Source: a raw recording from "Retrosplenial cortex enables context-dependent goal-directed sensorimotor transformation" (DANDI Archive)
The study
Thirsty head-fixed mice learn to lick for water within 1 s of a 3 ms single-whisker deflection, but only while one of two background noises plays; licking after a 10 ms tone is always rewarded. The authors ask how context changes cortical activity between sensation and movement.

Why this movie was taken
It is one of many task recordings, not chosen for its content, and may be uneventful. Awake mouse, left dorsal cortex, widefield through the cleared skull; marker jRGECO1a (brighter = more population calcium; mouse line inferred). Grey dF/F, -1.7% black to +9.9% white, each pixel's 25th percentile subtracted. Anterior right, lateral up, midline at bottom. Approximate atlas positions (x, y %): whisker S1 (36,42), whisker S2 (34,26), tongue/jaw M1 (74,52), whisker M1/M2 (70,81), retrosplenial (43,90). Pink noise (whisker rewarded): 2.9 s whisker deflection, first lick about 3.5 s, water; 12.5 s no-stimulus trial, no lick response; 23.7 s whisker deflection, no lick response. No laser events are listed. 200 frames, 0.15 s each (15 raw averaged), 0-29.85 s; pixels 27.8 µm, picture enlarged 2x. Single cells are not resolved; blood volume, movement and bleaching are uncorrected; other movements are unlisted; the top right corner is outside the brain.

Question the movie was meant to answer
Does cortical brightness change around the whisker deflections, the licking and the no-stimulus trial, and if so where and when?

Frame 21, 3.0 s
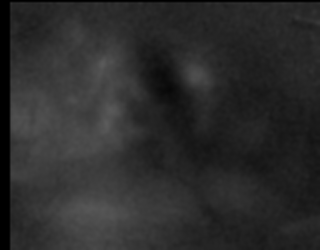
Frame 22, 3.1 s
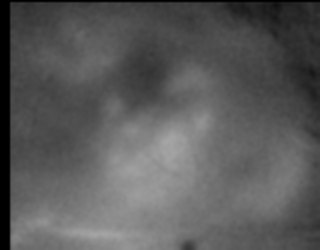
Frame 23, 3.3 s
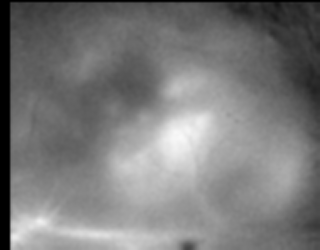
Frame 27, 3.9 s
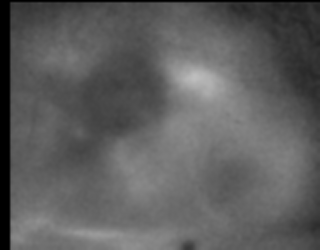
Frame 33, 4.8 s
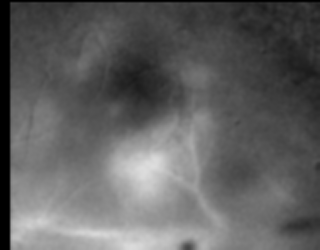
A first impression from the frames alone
The touch without a lick response triggers the same all-or-none limb and face surge, at least as strong as in the licked trial. Seen: both deflections are followed about 0.25-0.3 s later by an abrupt shared rise in forelimb, mouth and frontal cortex (3.1-3.3 s and 24.0-24.1 s). The second passes the display limit although no lick response is listed. Mouth cortex then falls sooner in the unlicked trial. Inference: the touch may start a stereotyped whole-body or orofacial action whose last step (tongue reaching the spout) is withheld, missed or late. On that reading, surge size would not encode the decision, and the persistence of mouth activity would reflect contact or drinking. A startle that recurs on every deflection is the main alternative. There is only one trial of each kind.

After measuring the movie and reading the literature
A touch without a recorded lick still ignites cortex
In one thirsty mouse, the single rewarded whisker touch without a recorded lick set off almost the same cortex-wide brightening as the licked touch in the same clip; a face and body movement is the likeliest cause, but no video or jaw or limb record was available to test it.

What is untested comes first. There is one rewarded touch without a recorded lick, and no jaw, tongue or paw video or raw spout trace. Cause and fate of the lick therefore remain inference, and 'all-or-none' or 'surge size does not encode the decision' cannot be drawn.

What is seen is clear. The mouse licked after the first whisker touch and not, by the record, after the second 21 s later. Both touches brightened whisker cortex within about 0.15-0.3 s and then, near 0.3 s, limb, mouth, tongue/jaw, frontal and retrosplenial cortex. Peaks match: hindlimb 8.6 vs 8.8%, tongue/jaw motor 8.1 vs 8.2%, whole field 5.0 vs 6.1%; mouth is equal or slightly lower. The maps correlate at 0.93, or 0.89 without clipped pixels and the sinus; four baselines agree. The no-stimulus trial did nothing. Mouth activity then fell sooner without a lick (1.05 vs 1.75 s) and limb areas dominated for about 3 s.

Across movies, 5 of 5 fully visible licked whisker or tone trials surge, in three mice, rewarded or not; one lick without a stimulus does not. Of three unlicked jRGECO1a touches only this one has a full surge; the others were in the unrewarded context, one under laser. Two touches in a tdTomato mouse gave nothing, although that mouse shows an unprompted 3.3% step of different pattern.

I favour a detected touch that launched a face-and-body movement without registered spout contact (55%). In PB188 the surge is up about 0.7 s before the listed lick, and the paper measures contact with a piezo sensor. Against confidence: texture outside the brain, my only motion hint, follows brightness (r 0.83); mouth dominance marks licking in this mouse but not in the other two; and a startle (28%), in the first minute of a session, is not excluded.

The paper analyses correct trials early and averages no-lick trials in a component analysis with a possibly movement-driven global component. The nearest work, PMC8285666, finds smaller responses in averaged misses; PMC8186564 finds widespread action activity absent in misses, and stimulus-evoked movements are known to drive cortical activity elsewhere. What is left is one vivid exception that averages would hide. The decisive test is all rewarded-context misses of this mouse aligned with video and the raw spout signal.

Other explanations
1. Real lick that was undetected or later than 1 s: about 25%, a sub-case of the 55% above. For: brief mouth-dominant phase like the unrewarded licked trial. Against a long late bout: mouth stays below HL from 0.9 to about 3.9 s. Needs the raw spout trace.
2. Startle, orienting or arousal reaction independent of choice: about 28%. For: limb dominance to about 3.6 s; the clip is from the first minute of the session (raw frames 2821-5820 of 552316). Against: 0 of 2 other unlicked jRGECO1a touches surge comparably, but both were in the unrewarded context and one under laser, so this rival is not excluded.
3. Covert plan or sensory/reward-expectation spread with no movement: about 9%. Against: 3 s of limb-dominated activity. For: retrosplenial and whisker cortex are among the areas larger in the unlicked trial.
4. Mostly blood, motion or stray light: about 8%. For: vessels and sinus brighten; texture tracks brightness; tdTomato shows an unprompted 3.2-3.3% whole-field step, so large non-calcium changes occur. Against: that step has another pattern (r -0.21 with hit, -0.34 with miss), touches in tdTomato give nothing, and onset is within 0.3 s. A late contribution is likely.
5. Surge size encodes no decision: cannot be tested with one trial each.

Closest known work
Nearest: PMC8285666 (opened, passages): same-lab widefield whisker detection with delayed licking; expert miss trials show smaller responses and diminished spread. Same: whisker touch, hits vs misses, dorsal cortex. Differs: averages; here one miss equals a hit. What is left as new is only this single-trial exception.
PMC13313688 (opened): source; averages lick and no-lick trials, names a global movement component.
PMC8186564 (opened): visual change task; widespread action activity follows body movement even before lick detection and is not seen in misses.
PMC9905016 (opened): sounds evoke stereotyped small body movements that explain evoked activity in visual cortex; no lick choice.
PMC13326863 (opened): tone-triggered whisking with whole-body twitches; auditory cortex cells.
PMC13733777 (opened): whisker Go/NoGo; alignment analysis on hits; defines misses, no such comparison in passages read.
PMC6859494 (opened): tongue/jaw motor neurons active with isolated small jaw movements.

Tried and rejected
- Repeated or spliced frames: none.
- Averaging and baseline: 15-frame averaging can blur onset by up to 0.15 s and hides order of areas, but cannot create a 3 s surge; subtracting one constant per pixel cannot create a change in time; the result survives four baselines. Choice of excerpt leaves n = 1.
- Display clipping or sinus: removed, r 0.89 and unlicked still larger.
- Corner texture as independent motion evidence: dropped, because it follows brightness.
- Mouth-over-limb phase as a general lick marker: dropped, fails in the other two mice.
- Spontaneous events as a pattern null: main-clip maximum 0.68; same mouse elsewhere 0.74.
- First summary script failed on a truncated trial and was rerun.
- Searches for misses with unregistered licks found no direct match.

